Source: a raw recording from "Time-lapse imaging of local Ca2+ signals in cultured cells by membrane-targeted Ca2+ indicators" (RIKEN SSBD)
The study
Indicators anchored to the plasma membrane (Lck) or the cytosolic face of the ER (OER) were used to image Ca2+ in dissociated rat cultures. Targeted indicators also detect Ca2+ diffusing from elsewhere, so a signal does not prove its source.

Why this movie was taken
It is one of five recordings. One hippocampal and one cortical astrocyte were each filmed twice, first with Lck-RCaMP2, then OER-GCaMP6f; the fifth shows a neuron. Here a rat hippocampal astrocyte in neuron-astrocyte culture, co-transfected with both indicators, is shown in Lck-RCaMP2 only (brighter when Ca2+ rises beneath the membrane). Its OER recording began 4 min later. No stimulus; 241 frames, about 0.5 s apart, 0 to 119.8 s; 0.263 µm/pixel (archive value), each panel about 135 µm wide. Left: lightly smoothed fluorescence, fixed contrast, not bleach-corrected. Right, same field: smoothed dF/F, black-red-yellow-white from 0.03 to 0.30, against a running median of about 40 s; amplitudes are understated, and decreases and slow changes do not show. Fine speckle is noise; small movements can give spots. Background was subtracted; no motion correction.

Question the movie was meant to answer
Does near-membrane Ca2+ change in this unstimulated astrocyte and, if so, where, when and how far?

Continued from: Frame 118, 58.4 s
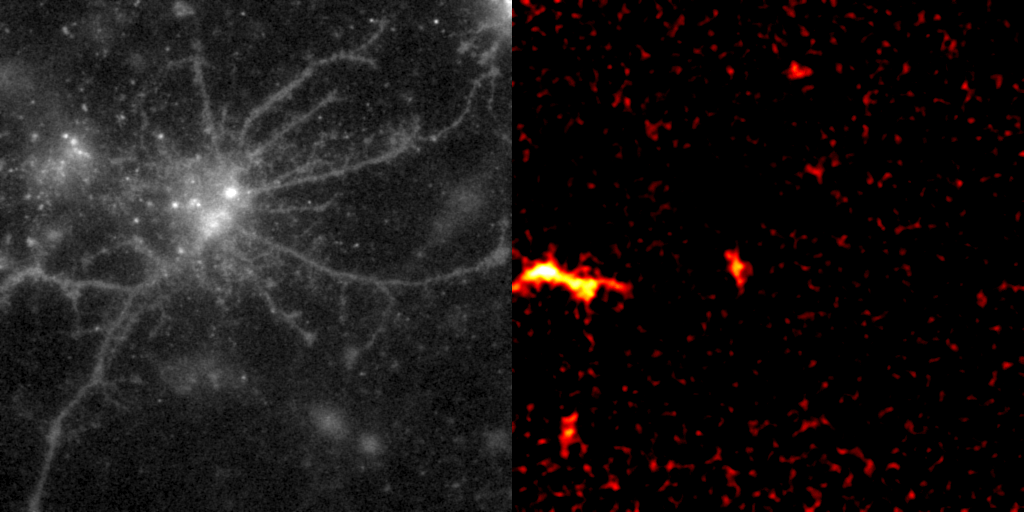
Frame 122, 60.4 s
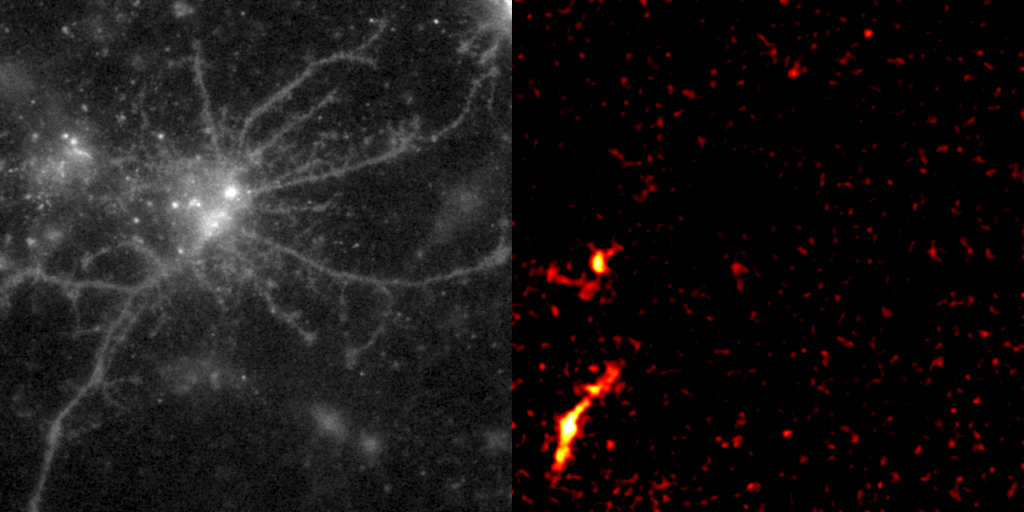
Ca²⁺ activity has shifted from the dying side process to the descending process, whose distal hotspot is firing again. From 58.4 to 59.9 s its Lck-RCaMP2 peak stayed near the original focus, dipping at 59.4 s as a second peak appeared about 7 µm farther out, then exceeded the display range. Only then did the active stretch jump about 13 µm somaward in 0.5 s, past the side-branch junction, to span roughly 32 µm. At 17.0 s the junction fired before the gap filled; this time signal extended continuously. Slow build-up followed by rapid spread suggests a recruitment threshold, probably through Ca²⁺-sensitised release, though influx is not excluded.

The side process faded to patches, consistent with clearance. Beside it, the tip of a fine curved branch lit at 59.4 s, where twig signal already reached at 58.9 s, then extended about 7 µm. Local spread or a shared trigger is plausible. The site below the soma has nearly cleared; the soma remains silent.

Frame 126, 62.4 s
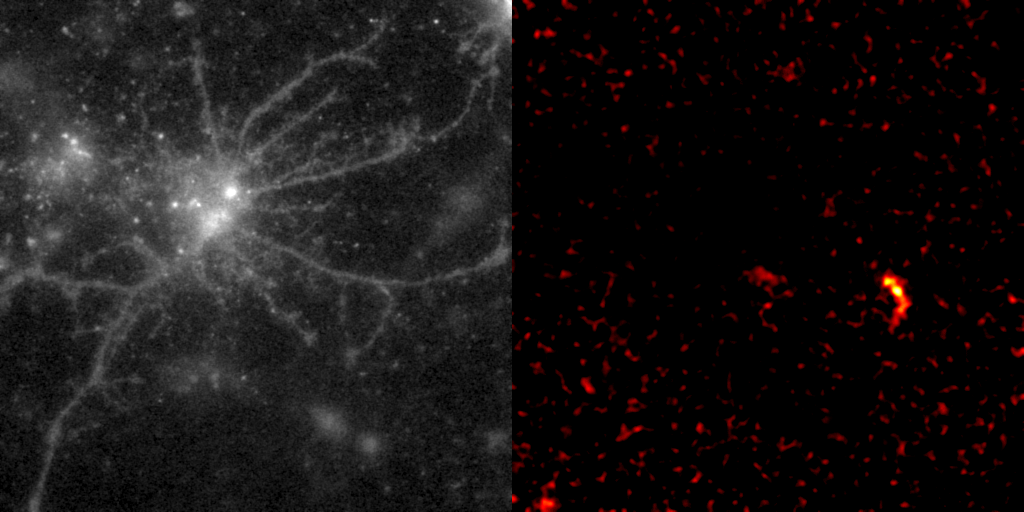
The descending process's Ca²⁺ event spreads both ways and then fails, while the hooked side branch ignites anew. By 60.9 s its Lck-RCaMP2 signal had gained about 9 µm at each end while the original focus dimmed. The strongest site was now at the edge of view, brighter than the stretch behind it, so fresh local release or entry there is likelier than diffusion alone; spread from beyond the field is possible. The somaward front stalled roughly 25 µm short of the silent soma. The process faded from 61.4 s and was almost clear by 62.4 s, the edge site last, consistent with clearance overtaking a failing source. The curved branch also faded.

The hooked branch rose within the last 0.5 s over about 15 µm next to its junction, but its parent shows no clear spread. A weaker patch near the base of the short process began at 61.9 s. About 25 µm of quiet space separates them, so independent ignition fits, though a shared trigger remains possible.

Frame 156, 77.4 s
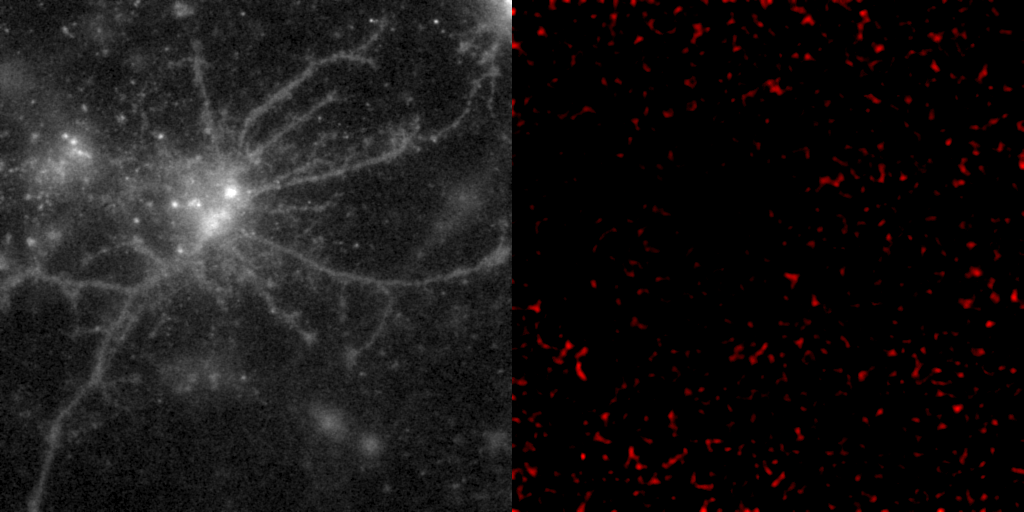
The parent of the hooked branch carries two Ca2+ waves toward the soma, both of which fail, and every process is now at baseline. First the hooked branch's event crossed its junction: by 63.4 s the parent's Lck-RCaMP2 rise was strong over about 20 µm, with its front some 13 µm nearer the soma than at 62.4 s. It then stalled about 20 µm short of the soma and cleared by about 66 s. This branch can therefore recruit its parent, as it did at 14 s.

The parent's distal hotspot ignited beyond the display range at 68.4 s and stayed raised for over 4 s, dipping only at 71.4 s, so supply was prolonged or repeated. For most of that time its inner edge held still. Between 72.4 and 73.4 s the signal then ran about 16 µm inward, until some 33 µm was active and the strongest stretch had left the hotspot. It stopped about 6 µm short of the hooked branch's junction and was nearly clear by 74.9 s. Delayed escape from a sustained site fits a recruitment threshold and then stepwise release or entry; supply from beyond the field may have fed the hotspot.

A shorter ascending process flashed at 65.9 s, and it and the hooked branch were active from 69.9 to about 71 s. No visible bridge joins them, so coincidence or a shared trigger could explain their timing. The soma remains silent.

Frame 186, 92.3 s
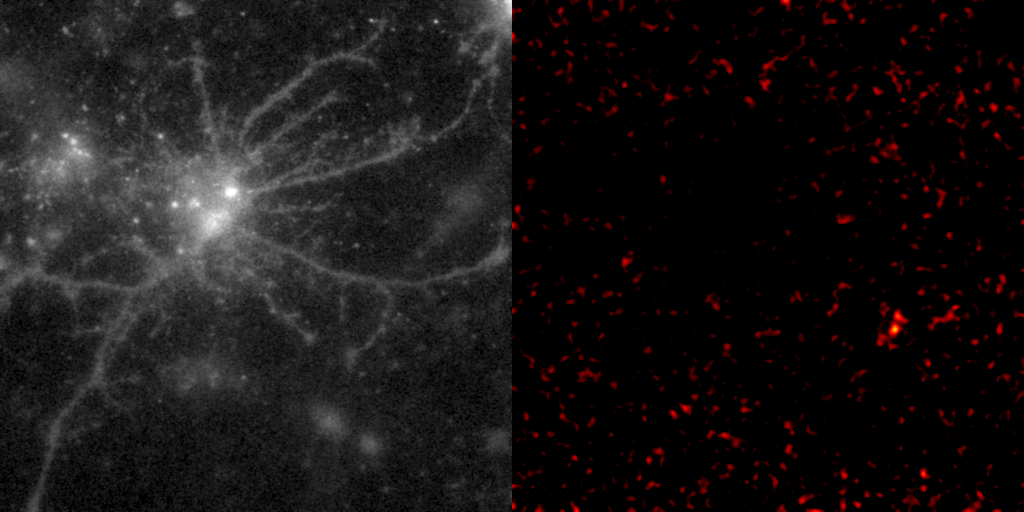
The hooked side branch is now the astrocyte's main active site, firing at least three times without recruiting its parent process. Lck-RCaMP2 rose in its inner half at 79.4 s, then 0.5 s later spanned about 14 µm with the brightest point some 8 µm farther out, so this rise spread away from the junction. It had nearly cleared by 81 s. A weaker rise at 89.4 to 90.3 s fell to baseline, and the branch refired at 91.8 s and is still weakly raised. Both peaks lie about 6 µm nearer the junction than the first event's brightest point, so the branch probably has several release or entry sites rather than one.

At 14 and 63 s this branch's events reached the parent. These rises stay put, which fits a recruitment threshold.

Weak foci on the short process's shaft at 79.9 s, beside the soma at 80.4 s and near the descending process's side-branch junction at about 83 s each vanished within about a second, so they failed locally or cleared quickly. The soma remains silent. The whole cell is far quieter: the summed active area is less than a tenth of that in the first 20 s.

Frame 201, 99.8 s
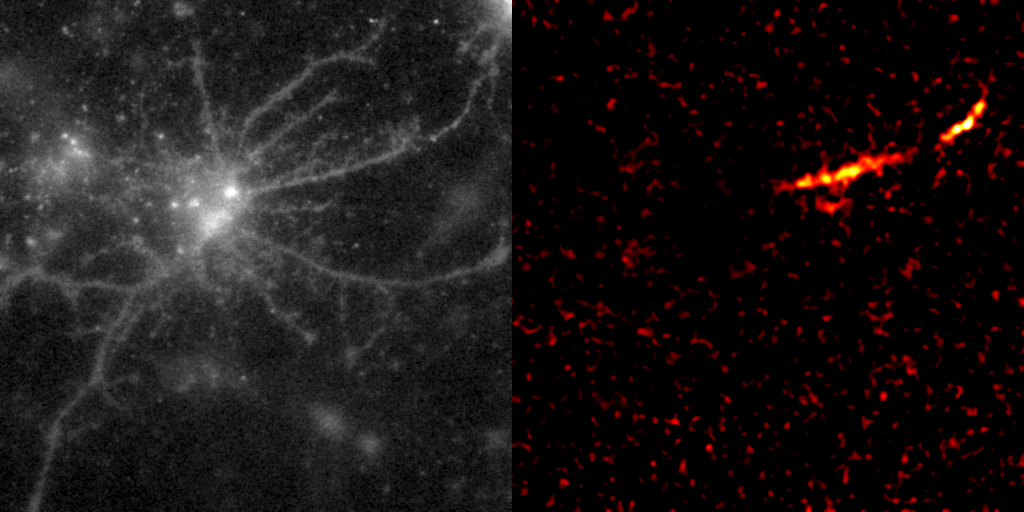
The astrocyte's contact-bound process and the neighbour's branch have fired together in large Ca²⁺ events, the strongest sign yet that the two cells' activity is linked. A weak precursor came at 94.3 s, when the bushy tip rose diffusely and a compact site flashed on the neighbour's branch. The tip was quiet by 96.3 s, but the neighbour's site kept flickering until 97.8 s. Between 98.3 and 98.8 s, Lck-RCaMP2 rose strongly along about 20 µm of the shaft and 16 µm of the neighbour's branch, with about 25 µm of quiet process between, including the bushy tip. Onset within the same 0.5 s across that gap fits a shared trigger, such as neuronal transmitter, better than a wave crossing the contact, although faster transmission or coincidence remains possible.

By 99.8 s the shaft signal had gained about 13 µm toward the contact, most of it in the first 0.5 s, while its inner end stayed put just short of the silent soma and a fine branch alongside brightened. The tip-initiated wave at 31.4 s ran inward, so this process can spread Ca²⁺ both ways. The neighbour's event stays in place and is dimming slightly. The hooked branch cleared by 93.8 s.

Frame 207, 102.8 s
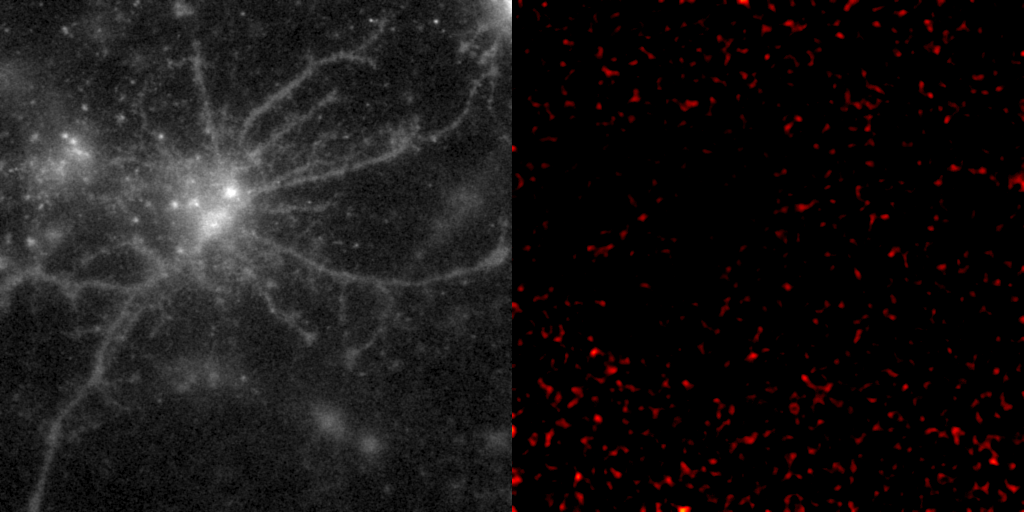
Both halves of the paired event end together: Ca²⁺ is cleared from the contact-bound process and the neighbour's branch almost in step, leaving the astrocyte without a clear event anywhere. Lck-RCaMP2 fell steeply in both within 0.5 s. By 100.8 s the shaft kept only a faint, patchy rise over about 20 µm, with at most a trace on the neighbour's branch, and both were at baseline by 101.3 s. The signal shrank in place, so pumps and exchangers probably took over once release or entry stopped along the whole stretch.

The outward spread went no further, and the last 8 µm or so before the neighbour's active branch never visibly filled. This still favours a shared trigger over a wave crossing the contact. The matched decline adds little, since similar clearance would produce it anyway.

The fine curved branch beside the opposite side process rose weakly over about 12 µm at 100.3 s and had gone by 101.3 s, so it probably failed locally. The soma remains silent.

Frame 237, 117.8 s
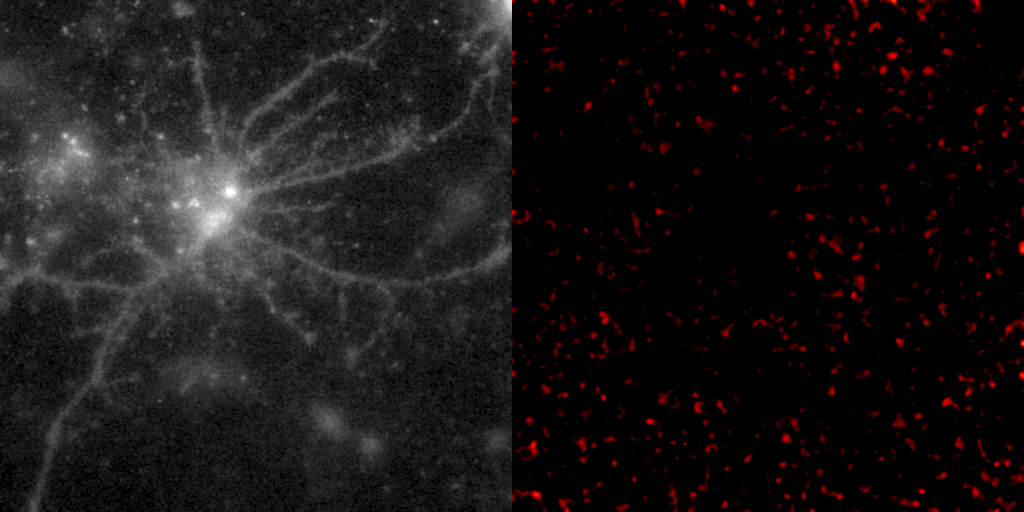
The parent of the hooked branch builds a weak Ca²⁺ rise into a strong outward-moving event and clears it, its first strong event next to the soma since about 19 s. Lck-RCaMP2 flickered faintly between the soma and the branch junction at 109.8 to 110.3 s, and smaller patches followed at 112.8 and 113.8 s. At 114.8 s about 14 µm lit up, starting some 8 to 10 µm from the soma. Over the next second the peak moved about 14 µm away from the soma while the inner part stayed raised, so 25 µm or more was active by 115.8 s. It faded from 116.3 s and was gone by 117.8 s, about 3 s after onset. Repeated weak rises followed by wide recruitment fit a threshold for Ca²⁺-sensitised release, though influx is possible. The front stopped about 7 µm short of the junction, so neither the hooked branch nor the soma was recruited.

With the inward waves this process carried at 63 and 73 s, it can evidently conduct Ca²⁺ both ways.

A compact site well below the soma was raised from 105.3 to 108.3 s, then gone; with no clear process there, a moving particle remains possible. A weak rise beside the opposite side process at 115.3 s also vanished. The astrocyte now shows no clear event.

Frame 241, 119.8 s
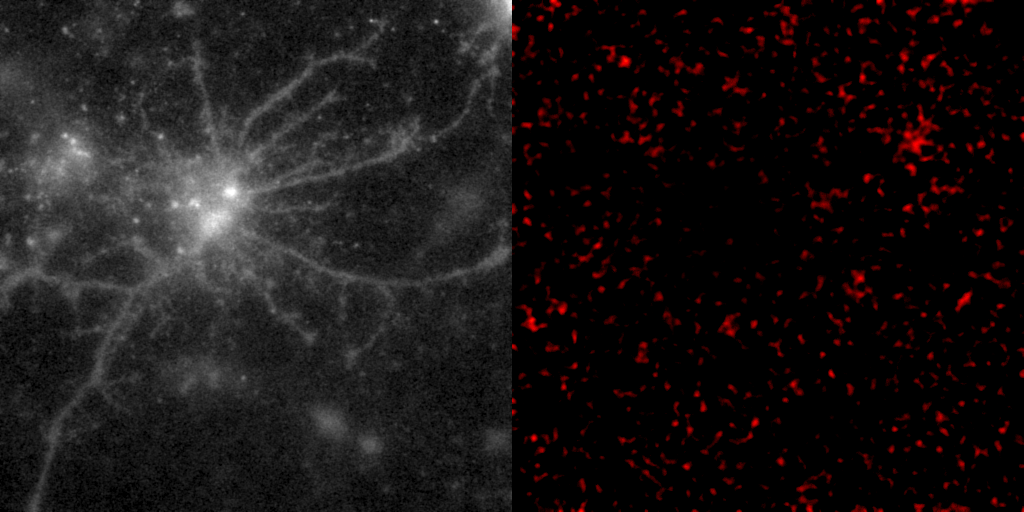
The contact-bound process is probably starting another local Ca²⁺ event as the recording ends. Lck-RCaMP2 rises weakly over about 12 µm of its bushy tip at 119.8 s, having been at baseline 0.5 s earlier. Many thin branchlets rising together fits local release or entry, but speckle is higher across the field here, so one frame leaves it tentative. This tip both launched the 31.4 s wave and dissipated weaker rises, so the outcome is open. A focus near the ascending process's tip at 118.3 s vanished in 0.5 s and may be noise.

Overall, near-membrane Ca²⁺ changes repeatedly in this unstimulated astrocyte. Events recur at preferred sites in separate processes, span from a few micrometres to about 45 µm, and usually clear within seconds. None visibly invades the soma, though a slow or small somatic rise could be missed. Threshold-like recruitment suggests Ca²⁺-sensitised release, but this sensor alone cannot separate ER release from influx, and the later OER recording cannot be matched event by event.

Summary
This astrocyte generates Ca²⁺ events in separate processes without a stimulus, and Lck-RCaMP2 reports them near the membrane. Local release or entry probably starts each event, sometimes recruits neighbouring sites, and ends when pumps and exchangers outpace supply. Activity was dense early: a side process fired from its fork at 9.5–10.5 s, the ascending process and hooked branch at 12.5 s, and the hooked branch's event then travelled into its parent and stalled by 15.5 s. The descending process fired over about 45 µm at 17.0 s. The contact-bound process carried an inward wave at 31.4 s that failed. Preferred sites then refired: the opposite side process at 57.4–58.4 s and the descending process at about 60 s. The hooked branch's parent carried inward waves at about 63 and 73 s and an outward one at about 115 s. At 98.8 s the contact-bound process and the neighbour's branch fired together, clearing by 101.3 s. Activity became much sparser after about 77 s, and a tentative rise in the bushy tip closed the recording. Two slowly drifting spots that match no process are probably labelled particles.

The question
Yes: near-membrane Ca²⁺ changes repeatedly in this unstimulated astrocyte. The movie answers whether and where clearly, and when and how far only partly. Events arise in most major processes and fine branchlets, span from a few micrometres to about 45 µm (17.0 s), and usually clear within seconds. Some spread inward (14.0, 31.4, 63.4, 73.4 s), outward (99.3, 115.8 s) or both ways (10.0, 60.9 s). None visibly invades the soma. Half-second sampling often hides the origin, the field edge cuts off some events, and the running baseline hides slow changes. The Ca²⁺ source is not answered. The later OER recording shows rises near the ER at several of the same places, including the side-process fork, the contact-bound process, the parent's distal end and the distal descending process, but it was not simultaneous and cannot show which source came first.

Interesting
1. The contact-bound process and the neighbour's branch rose together within 0.5 s at 98.8 s, with quiet process between. A shared trigger, perhaps neuronal transmitter, could link the cells. Confidence is low to moderate, as this is one strong pairing. Test coincidence against time-shifted traces in longer recordings, then block neuronal firing, transmitter receptors or gap junctions.

2. Events stop short of the soma, whose larger volume or stronger clearance may isolate the processes. In mouse hippocampus, propagation from distal processes to the soma is conditional [PMC11089000]. I am confident that no visible invasion occurred, but not of the mechanism: bright sensor puncta and membrane far from active sites could dilute a somatic rise. Test with a cytosolic indicator and graded IP3 uncaging in a process.

3. Weak or stationary rises often stay local, while some build up before spreading rapidly (58.4–60.4 s, 68.4–73.4 s, 109.8–115.8 s). This suggests a recruitment threshold; confidence is moderate for the pattern and low for IP3 receptors, since in other astrocytes losing IP3R2 reduces but does not abolish such events and influx also contributes [PMC8216559]. Test with faster simultaneous Lck and OER imaging, external Ca²⁺ removal, and IP3-receptor loss.

